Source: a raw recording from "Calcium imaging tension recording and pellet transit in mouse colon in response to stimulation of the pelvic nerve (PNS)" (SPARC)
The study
The colon was excised from adult mice of both sexes, flushed of its contents and perfused with oxygenated Krebs-Ringers solution at 35 degrees. The study asks how pelvic nerve stimulation affects colonic motility. It is ongoing and part of a larger mapping of the mammalian colonic nervous system.

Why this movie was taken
It is one of many recordings of the middle colon; others film cholinergic neurons or interstitial cells of Cajal. Here GCaMP6f is in nitrergic (nNOS) myenteric neurons. Grey is GCaMP, brighter when calcium rises. Single widefield view; the file name reads 20X, and F probably means female. Stimulation is 20 Hz for 10 s; its onset is not stated. There are 479 frames, each the mean of 5, covering 0 to about 120 s if 0.05 in the file name means seconds a frame (about 0.25 s per frame shown). Averaging blurs faster events. The scale is uncertain. Movement and bleaching are not corrected, so brightness can also change with shift or focus. One contrast is used throughout, gamma 0.8. The recording was not chosen for its content and may be uneventful.

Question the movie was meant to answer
Do calcium signals in nitrergic myenteric neurons, or the position of the tissue, change during the recording with pelvic nerve stimulation, and if so when and where?

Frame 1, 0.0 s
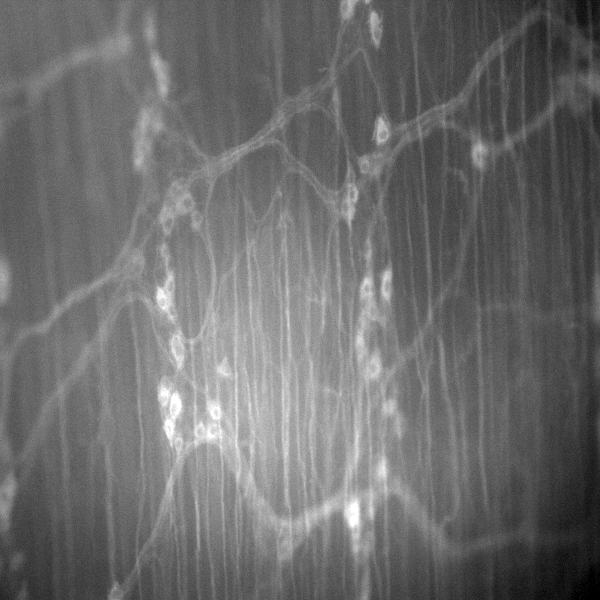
The tissue is the myenteric plexus of the mouse middle colon, the nerve network between the two muscle layers, with GCaMP6f reporting calcium only in its nitrergic neurons. Their cell bodies sit in small ganglia lined up in chains, joined by thick internodal strands, while fine parallel fibres run along the chains. These fibres are probably inhibitory motor axons in the circular muscle, which would make their direction circumferential.

In the colon generally, most nNOS neurons are inhibitory motor neurons and some are descending interneurons. Action potentials open calcium channels, and the calcium rise drives nNOS. Nitric oxide then relaxes muscle, directly and through interstitial cells, letting the gut ahead of a contraction receive content. Pelvic parasympathetic axons excite myenteric neurons largely through nicotinic synapses, so 20 Hz stimulation tests whether this inhibitory population is recruited, directly or via interneurons, and whether the muscle then moves the plexus.

Many somata show a cytoplasmic ring around a dark nucleus, as expected for GCaMP kept out of the nucleus. Several neurons in the lower ganglia are much brighter than their neighbours, which could mean higher calcium, stronger expression or sharper focus and illumination. One frame cannot separate these, nor show whether the muscle is quiet, so this serves as the reference state.

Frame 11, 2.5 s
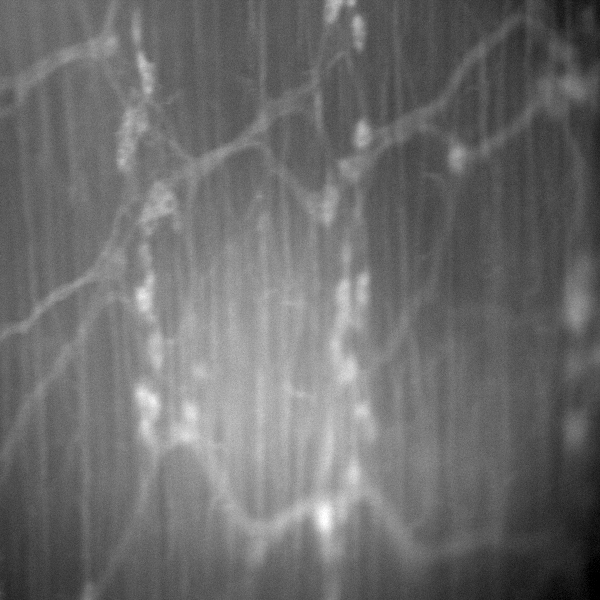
The colon wall is already moving, so the first frame was not a resting state. The whole plexus slides sideways, across the fine fibres and so probably along the length of the gut. It creeps for the first second, then speeds up, moving fastest in the last half second. The lowest ganglion travels about one and a half times as far as the upper ones, a slight turn, yet spacing between the two central chains barely changes. This patch is therefore mainly being carried, probably by muscle contracting outside the view, rather than shortening strongly itself.

The wall also shifts in depth or tilts: nuclear rings blur in the central and lower ganglia, while the upper-left ganglion becomes sharper. The duller lower somata are thus no evidence of falling calcium, and no neuron brightens clearly apart from this focus change. Without the stimulus onset, spontaneous and nerve-evoked movement cannot be separated.

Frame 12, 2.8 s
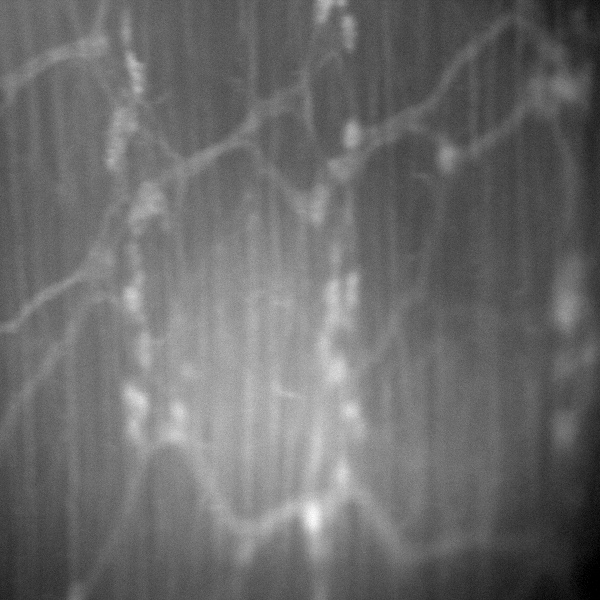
The wall keeps sliding the same way, probably along the gut, with no sign yet of slowing or reversal. Ganglia at the top, bottom and edges now travel almost equally, about 2% of the field width in this quarter second, so the turn seen earlier has largely stopped. The two central chains keep their spacing, so the patch is still carried almost as a rigid sheet, most likely by longitudinal muscle or a contracting segment outside the view.

No nitrergic neuron clearly raises its calcium. The brightest lower neuron stays brightest, and somata and fine axons mostly soften, while a short process lying along the motion stays crisp. That pattern points to movement smear within the averaged frame, which may also explain some of the blur I attributed to depth or tilt at 2.5 s.

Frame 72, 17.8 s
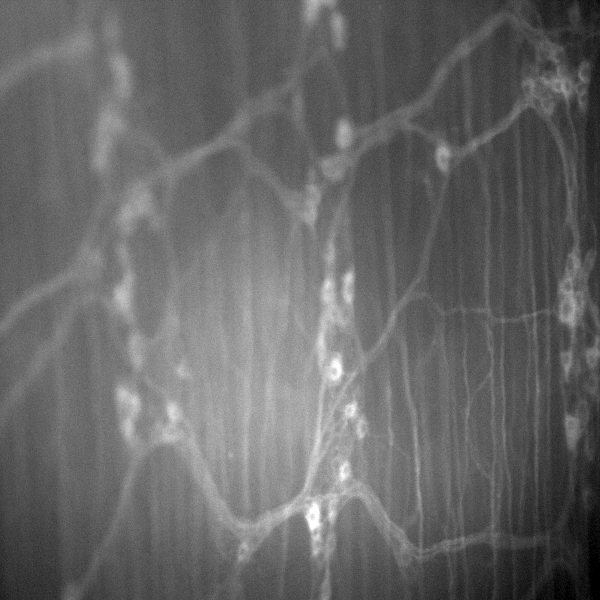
The colon wall is moving back and forth, which now argues against a single one-way slide. The plexus is carried one way by 5.3 s, swings the other way by 10.3 s across about 5% of the field, and drifts most of the way back by 15 to 18 s. Chain spacing changes by only a few percent, so these ganglia are still mainly transported, probably by rhythmic or tonic muscle activity largely outside the view.

The wall also rocks in depth. Somata and strands come into focus on one side of the field as they soften on the other, and the pattern follows the swing. That restores depth or tilt as a major cause of the earlier blur, which I over-attributed to smear. Fine axons can be crisp while a nearby strand is soft, supporting their place in a separate muscle layer.

No neuron shows a calcium rise separable from focus. In a similar preparation nearly all nitrergic neurons show small calcium transients at about 0.8 Hz between contractions (PMC11937701). Here rapid brightness changes in the somata are only about 1 to 3%, often follow local background or focus, and show no shared rhythm near that rate, so such tonic activity could be present but hidden. The brightest lower neuron is also near the top of the display range, where a further rise would not show.

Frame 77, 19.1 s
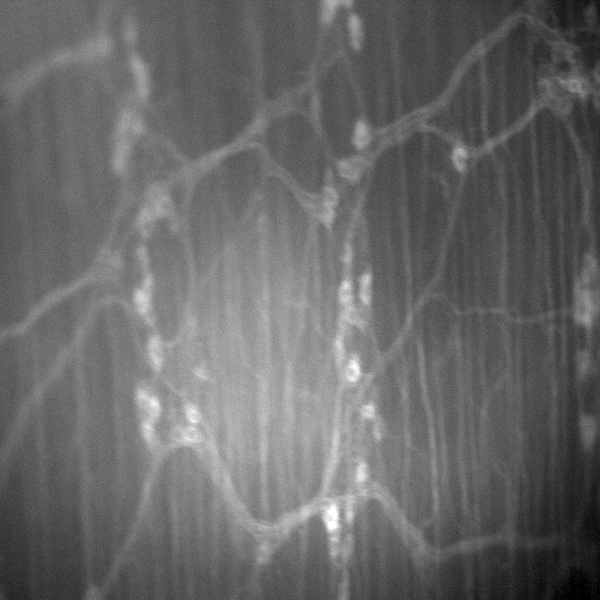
The colon wall is sliding again along the probable long axis of the gut, and accelerating. The plexus moves about 3% of the field in 1.25 s, with the step per quarter second roughly doubling to about 0.8%, still less than half the speed at 2.8 s. Ganglia on the trailing side travel slightly farther than those ahead, but chain spacing changes by only about 1%. Muscle is therefore still mostly carrying this patch, probably by contracting or relaxing outside the view.

The wall also tilts as it slides. Neurons and strands on the trailing side sharpen, while the leading ganglion loses its nuclear rings. A thin process lying along the motion softens too, which movement smear would largely spare, so the main cause here is depth.

The lower trailing neurons look brighter, but their dark nuclei and the adjoining strand sharpen with them, so focus explains this better than calcium. No separate nitrergic response is visible, and the cause of the movement remains open.

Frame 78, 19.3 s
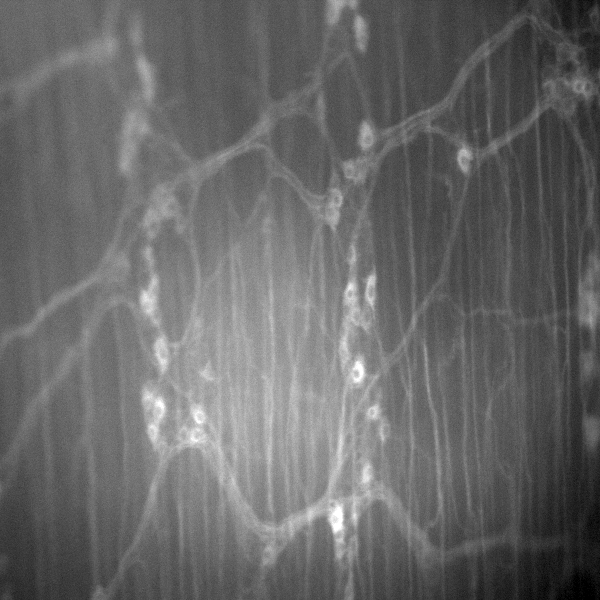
The colon wall keeps sliding the same way, probably along the gut, by nearly 1% of the field, so the speed-up noted at 19.1 s has largely levelled off. Trailing ganglia again move farther than leading ones, but by so little that muscle still mainly carries the plexus rather than shortening it strongly here.

Neurons regain dark nuclei in both central chains and in the upper ganglion ahead. Fine fibres crossing the motion become crisp, whereas a thin process lying along it does not sharpen and the lower strand softens slightly. Less smear fits this pattern, so the wall probably slowed within this averaged frame, although a change in depth also contributes. I gave smear too little weight at 19.1 s.

The central neuron's brighter ring appears as its nucleus darkens, as expected from sharper imaging. No nitrergic neuron shows a separable calcium rise, so this movement cannot be tied to their recruitment.

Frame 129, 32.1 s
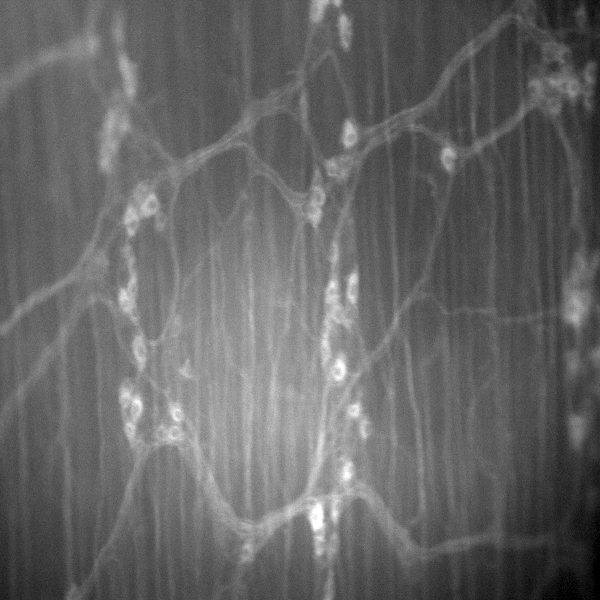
The colon wall now moves mainly in depth, then sideways. After the earlier slide the plexus stays within about 2% of the field for some 10 s, yet the wall rises or sinks. At 21.6 s fine circumferential fibres are crisp while the lower strand is soft; by 23.6 s the strand's axon bundles resolve. The tissue then defocuses from one side until almost everything blurs at 27.9 s, and recovers by 30.1 s. This order supports motor axons and plexus lying at different depths. Tone changing outside the view, or gut bending, could lift the wall this way.

During this pause the left and central chains separate by about 3%, a slight stretch or tilt along the gut. Between 30.1 and 32.1 s the plexus is carried about 3%, probably along the gut; the trailing chain now moves slightly farther than the leading one, so the gap begins to close again by about 1%.

The upper leading ganglion looks brighter, but its dark nuclei sharpen too, and the neurons at the opposite edge were carried into view. No nitrergic calcium rise is separable from motion, so neither recruitment nor a nerve-evoked response can be claimed.

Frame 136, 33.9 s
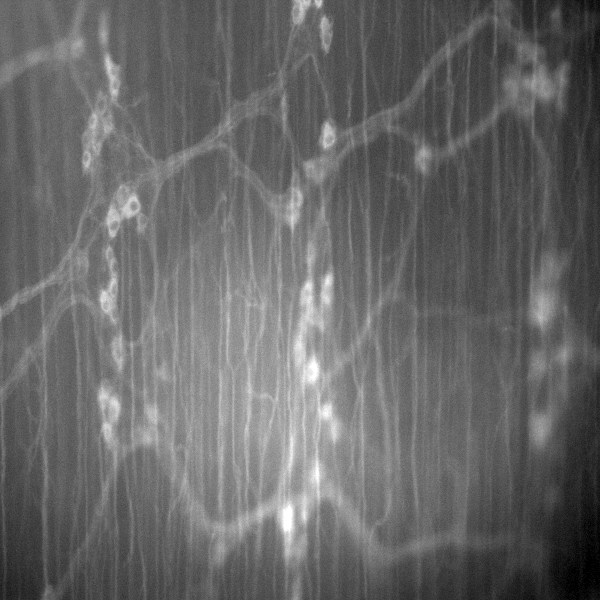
The colon wall now slides again along the gut's probable long axis, at a fairly steady pace that eases at the end, and this time the patch also shortens. Trailing neurons travel about 5% of the field but leading ones about 3%, so the chains draw together by roughly 3%, undoing the earlier widening. Spacing along the chains hardly changes. That one-directional loss suggests modest longitudinal muscle shortening here, though tilt could account for some of it.

The wall tilts as well. Neurons in the upper leading ganglion regain dark nuclei, while central, lower and trailing ganglia and their strands blur. In the same areas fine circumferential axons become crisp, and a cross-branch resolves between two of them. Smear cannot explain axons sharpening across the motion, so the focus has probably passed from plexus to circular muscle, where inhibitory motor axons would run and branch.

The bright lower neuron fills in as its ring is lost, and neighbouring axons brighten as they resolve; neither is a separable calcium rise.

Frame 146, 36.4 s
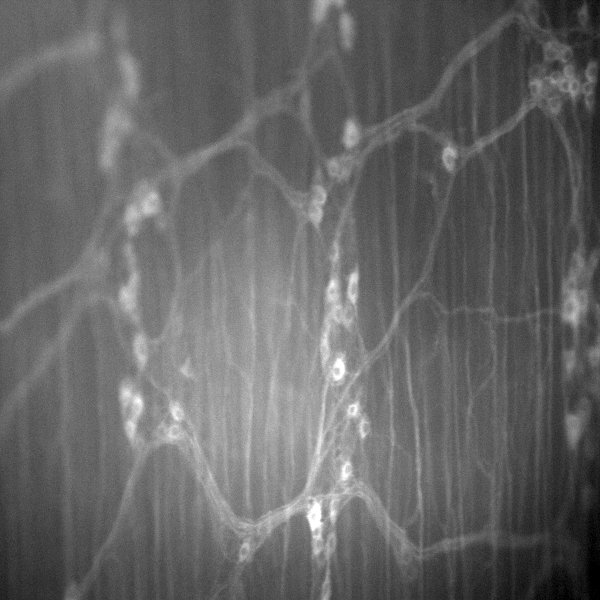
The colon wall reverses, swinging back along the gut's probable long axis, and the change in depth comes first. Between 33.9 and 34.4 s the circumferential axons soften while the plexus has barely moved; the plexus then slides about 4% of the field, easing after 35.6 s.

The ganglia now ahead travel farther than those behind, so the left and central chains move apart by roughly 3%, while spacing from the central to the right chain hardly changes. The earlier shortening is thus largely undone, as expected if longitudinal muscle there relaxes or is stretched. Tilt alone would need about 14 degrees to foreshorten the patch by 3%, which would probably blur it far more, so some real strain is likely.

Focus returns to the plexus in the central, lower and right ganglia: nuclear rings reappear and strands split into axon bundles, while the upper left ganglia defocus. The central neuron's bright ring appears with its dark nucleus, so no nitrergic calcium rise is separable from this focus change.

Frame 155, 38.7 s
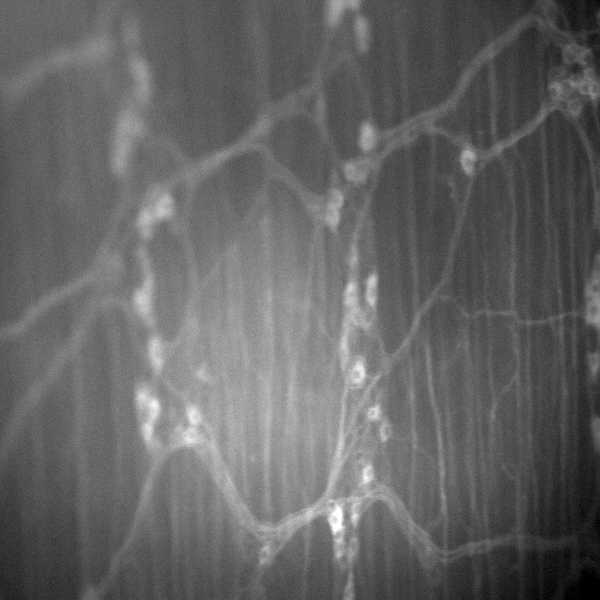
The colon wall continues the return swing, so the easing after 35.6 s was not its end. The plexus is carried another 3% of the field, probably along the gut, at about 1.4% per second, far slower than the early slide at 2.8 s. Lower and right ganglia travel slightly farther than upper left ones, which implies a small turn or shear, and the left and central chains separate by a further 1 to 2%. This fits continued gentle lengthening as longitudinal muscle relaxes or is pulled from outside the view, but a passive stretch would look the same.

Neurons and strands in the left and central plexus gradually soften, while several fine axons nearer the right chain stay resolved despite crossing the motion. A change in depth or tilt therefore explains the blur better than smear. The central neuron's ring dims as its outline softens, so its calcium need not have fallen. No nitrergic neuron shows a separable rise, and this slow movement cannot be assigned to nerve stimulation.

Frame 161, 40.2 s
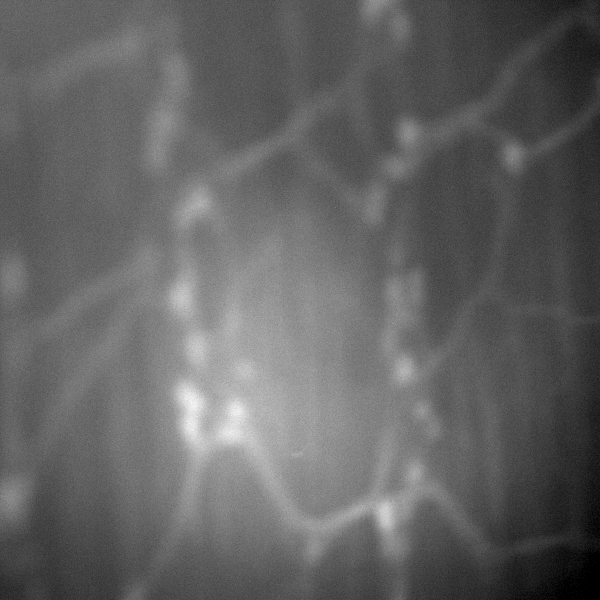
The colon wall's slow drift has become a fast slide, probably along the gut. The plexus is carried about 7 to 8% of the field, and its pace roughly triples to over 2% per quarter second, as fast as at 2.8 s. The gentle movement at 38.7 s was therefore its slow beginning. Lower ganglia outrun upper left ones and chains separate by only about 2%, so muscle mostly outside the view probably drags the patch, with slight turning and stretch.

The wall also leaves focus: nuclear rings vanish, and neurons round out in every direction. A tiny structure travelling with the tissue becomes distinct meanwhile, so depth explains this better than smear. Circumferential axons fade too, unlike at 33.9 s, so the focus may have left the plexus on the side away from the circular muscle.

The lower left neurons stay bright, perhaps slightly brighter, despite blur that should dim them. A calcium rise is possible, but they moved into a brighter area and neighbouring somata merge, so nitrergic recruitment remains unproven.

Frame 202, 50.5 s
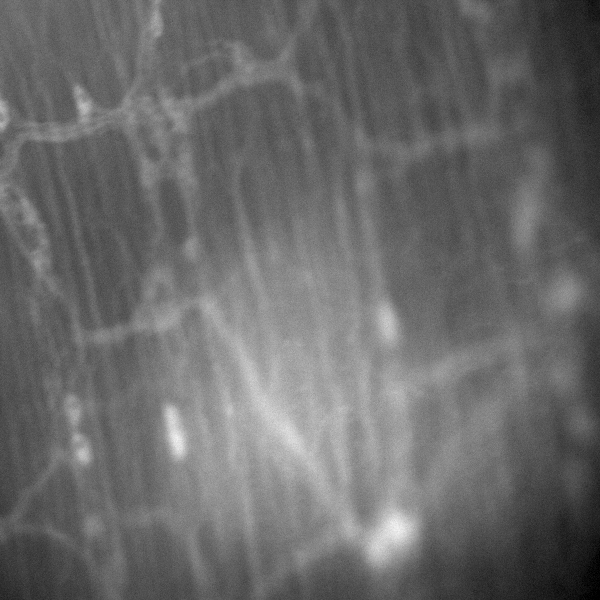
The colon wall makes its largest movement so far: the plexus slides about three-quarters of the field, probably along the gut, bringing different nitrergic ganglia into view. By 42 s the left and central chains have spread about 8% along the gut, as if pulled. The tissue travels at about 13 to 14% per second until 45.2 s while landmarks draw together by about 9% along the motion between 43.7 and 46.9 s, with little change across it. That suggests longitudinal shortening or release of the stretch.

After a pause of about 1.5 s, the wall reverses by 48.7 s and recovers roughly a tenth of the field by 50.5 s. From about 47 s landmarks also close up by roughly 8% around the circumference, all over this patch and in sharply focused tissue, so circular muscle is probably contracting here. In a similar preparation, large neurogenic contractions run in this order: movement with longitudinal muscle calcium, a pause, then circular muscle calcium and local contraction (PMC11937701). The cause of this one cannot be seen.

The neurons I suspected at 40.2 s brighten in the field's brighter centre and dim beyond it, weakening the calcium explanation. One isolated neuron is brightest from about 46 to 50 s, but its signal reaches the display limit, so no peak can be timed. At the same place on the way in and on the way out it is about equally bright, so illumination and focus explain most of it.

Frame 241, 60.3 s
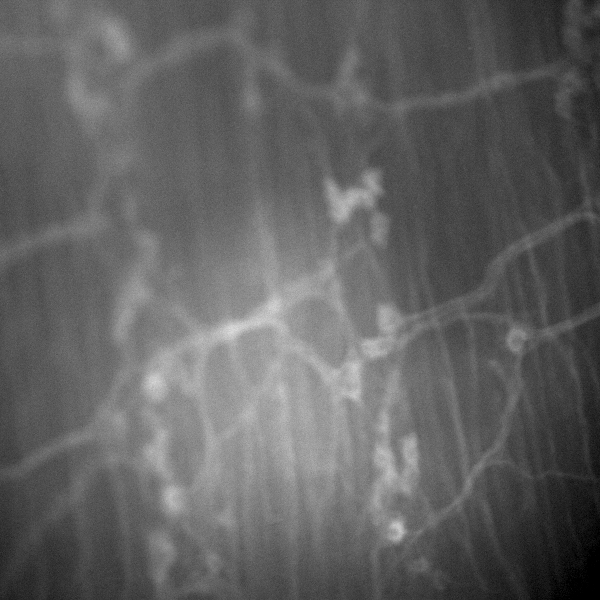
The colon wall swings back, probably along the gut, while staying contracted around the circumference. The plexus returns about two-thirds of the field at 8 to 10% per second until 57 s, then slows to about 2% per second. It also shifts about 16% of the field around the circumference, mostly before 57 s, so it does not retrace its outward path.

Circumferential closing continues to about 53 s. When the central chain re-enters, its neurons sit about 13% closer together than before the slide, and this hardly changes up to 60.3 s. Along the gut, the central chain and a node beside it are about a quarter farther apart than before. Opposite changes on two axes cannot come from tilt or magnification. Circular muscle therefore probably holds a contraction here while the wall is stretched or squeezed longer. The left and central chains separate by a further 5 to 8% from 55.2 to 60.3 s.

The wall tilts: almost everything is soft by 52.2 s, ganglia return to focus by 55.2 s, and later the right-hand neurons keep nuclear rings while the left ones soften.

The whole field brightens to a maximum near 53 s and then fades, strands and haze as well as neurons. Crowded tissue, depth or axonal calcium could do this. The left-chain neurons blaze at 55.2 s, then fade, but in the field's bright centre, so illumination and focus probably dominate. A calcium rise remains possible but unproven.

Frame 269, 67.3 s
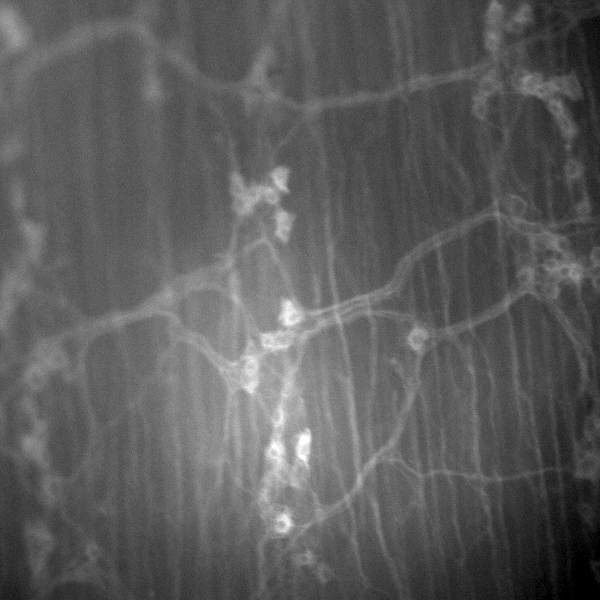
The colon wall continues its return swing, probably along the gut, with its circumferential contraction still held. The plexus is carried another 16 to 19% of the field: it slows from over 4% per second to almost a halt around 63 s, then speeds up again to nearly 3%. Muscle tone or tension on the segment is still changing. Neurons of the central chain stay about 13% closer together around the gut, and the node beside it about a quarter farther away along it, than before the large slide, with little change in either distance. Lower ganglia outrun upper ones, a turn of about 2 to 4 degrees.

Blur peaks near 62.5 s, and plexus bundles and circumferential axons then resolve together. They stay crisp as movement resumes, so depth was the main cause. The wall shifted, or the operator refocused.

Nitrergic neurons of the central ganglia brighten by about 10 to 15% from 63.8 to 67.3 s as they drift toward the brighter centre of the field. The most obvious one gains about 14%, its neighbours about 10%, and the tissue around it brightens in proportion. Illumination therefore explains the change better than calcium, and no neuron stands out as recruited.

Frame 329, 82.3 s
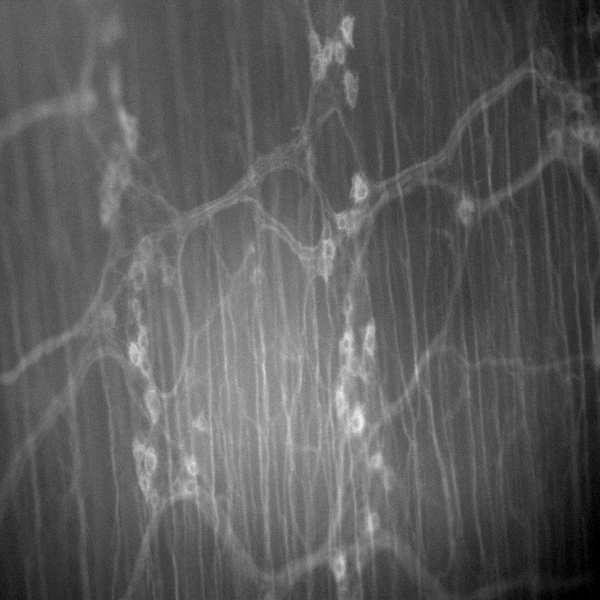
The colon wall now releases its contraction, and the patch returns toward the shape it had before the large slide. Between about 72 and 82 s, nitrergic neurons in the central chain spread apart by about 12% around the circumference, recovering most of the 13% they had lost. The central chain and the node beside it draw about 15% closer along the gut, undoing much of the earlier lengthening. The two changes begin together; circumferential spread mostly levels off by 77 s, while axial shortening continues. Tilt cannot lengthen tissue, and magnification would not change the axes oppositely, so this is real strain. Circular muscle is therefore probably relaxing, with elastic recoil or longitudinal muscle shortening the other axis.

Inhibitory motor neurons could assist, but the movie cannot show that. In mouse colon, blocking nitric oxide synthesis did not alter the duration of these large contractions (PMC11937701), so relaxation need not depend on it.

The plexus also travels about 20% of the field circumferentially, fastest from about 70.5 to 72.3 s, back toward its starting place, while reversing direction along the gut.

By 82.3 s, circumferential axons and nuclear rings in the left and central chains are crisp. The bright lower-central neurons stay bright until 77 s, then dim together as the bright centre falls beside them. Calcium could be falling, but illumination and focus could explain it, so nitrergic recruitment remains unproven.

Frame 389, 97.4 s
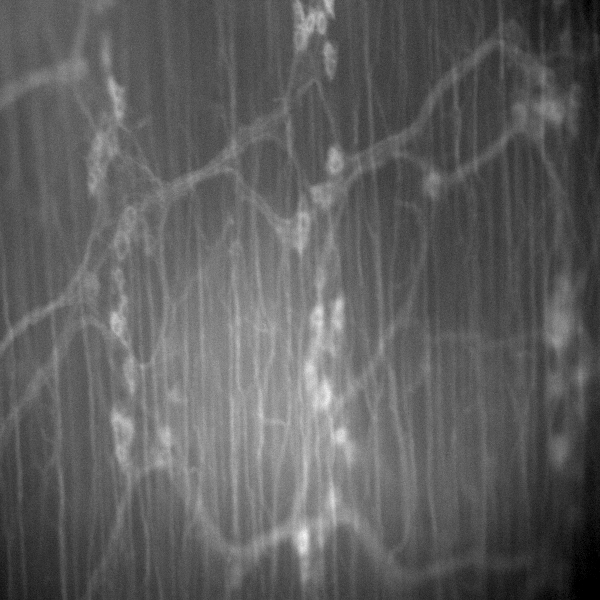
The colon wall resumes mostly carrying the plexus, first gently and then with a faster reversal. Along the gut's probable long axis, the ganglia creep about 6% of the field until 92.4 s, then return about 10% at a quickening pace, while drifting more steadily around the circumference. The central chain and its neighbouring node draw about 6% closer over the interval, most of it after 88 s, while circumferential spacing stays within about 1%. They end as close as they were before the large slide, so this is probably the slow tail of recovery rather than a new longitudinal contraction, although tilt during the reversal could contribute.

Depth changes too. At 84.9 s the lower central strands resolve while circumferential axons fade. After 92.4 s the central and lower neurons lose their rings as a cross-branch between axons becomes crisp, again supporting motor axons in a separate muscle layer.

The lowest central neurons look brighter at 97.4 s, but they fill in as they blur, moved inward from the dim edge, and adjoining fibres brighten too. No nitrergic calcium rise is separable, and the reversal cannot be assigned to the pelvic nerve.

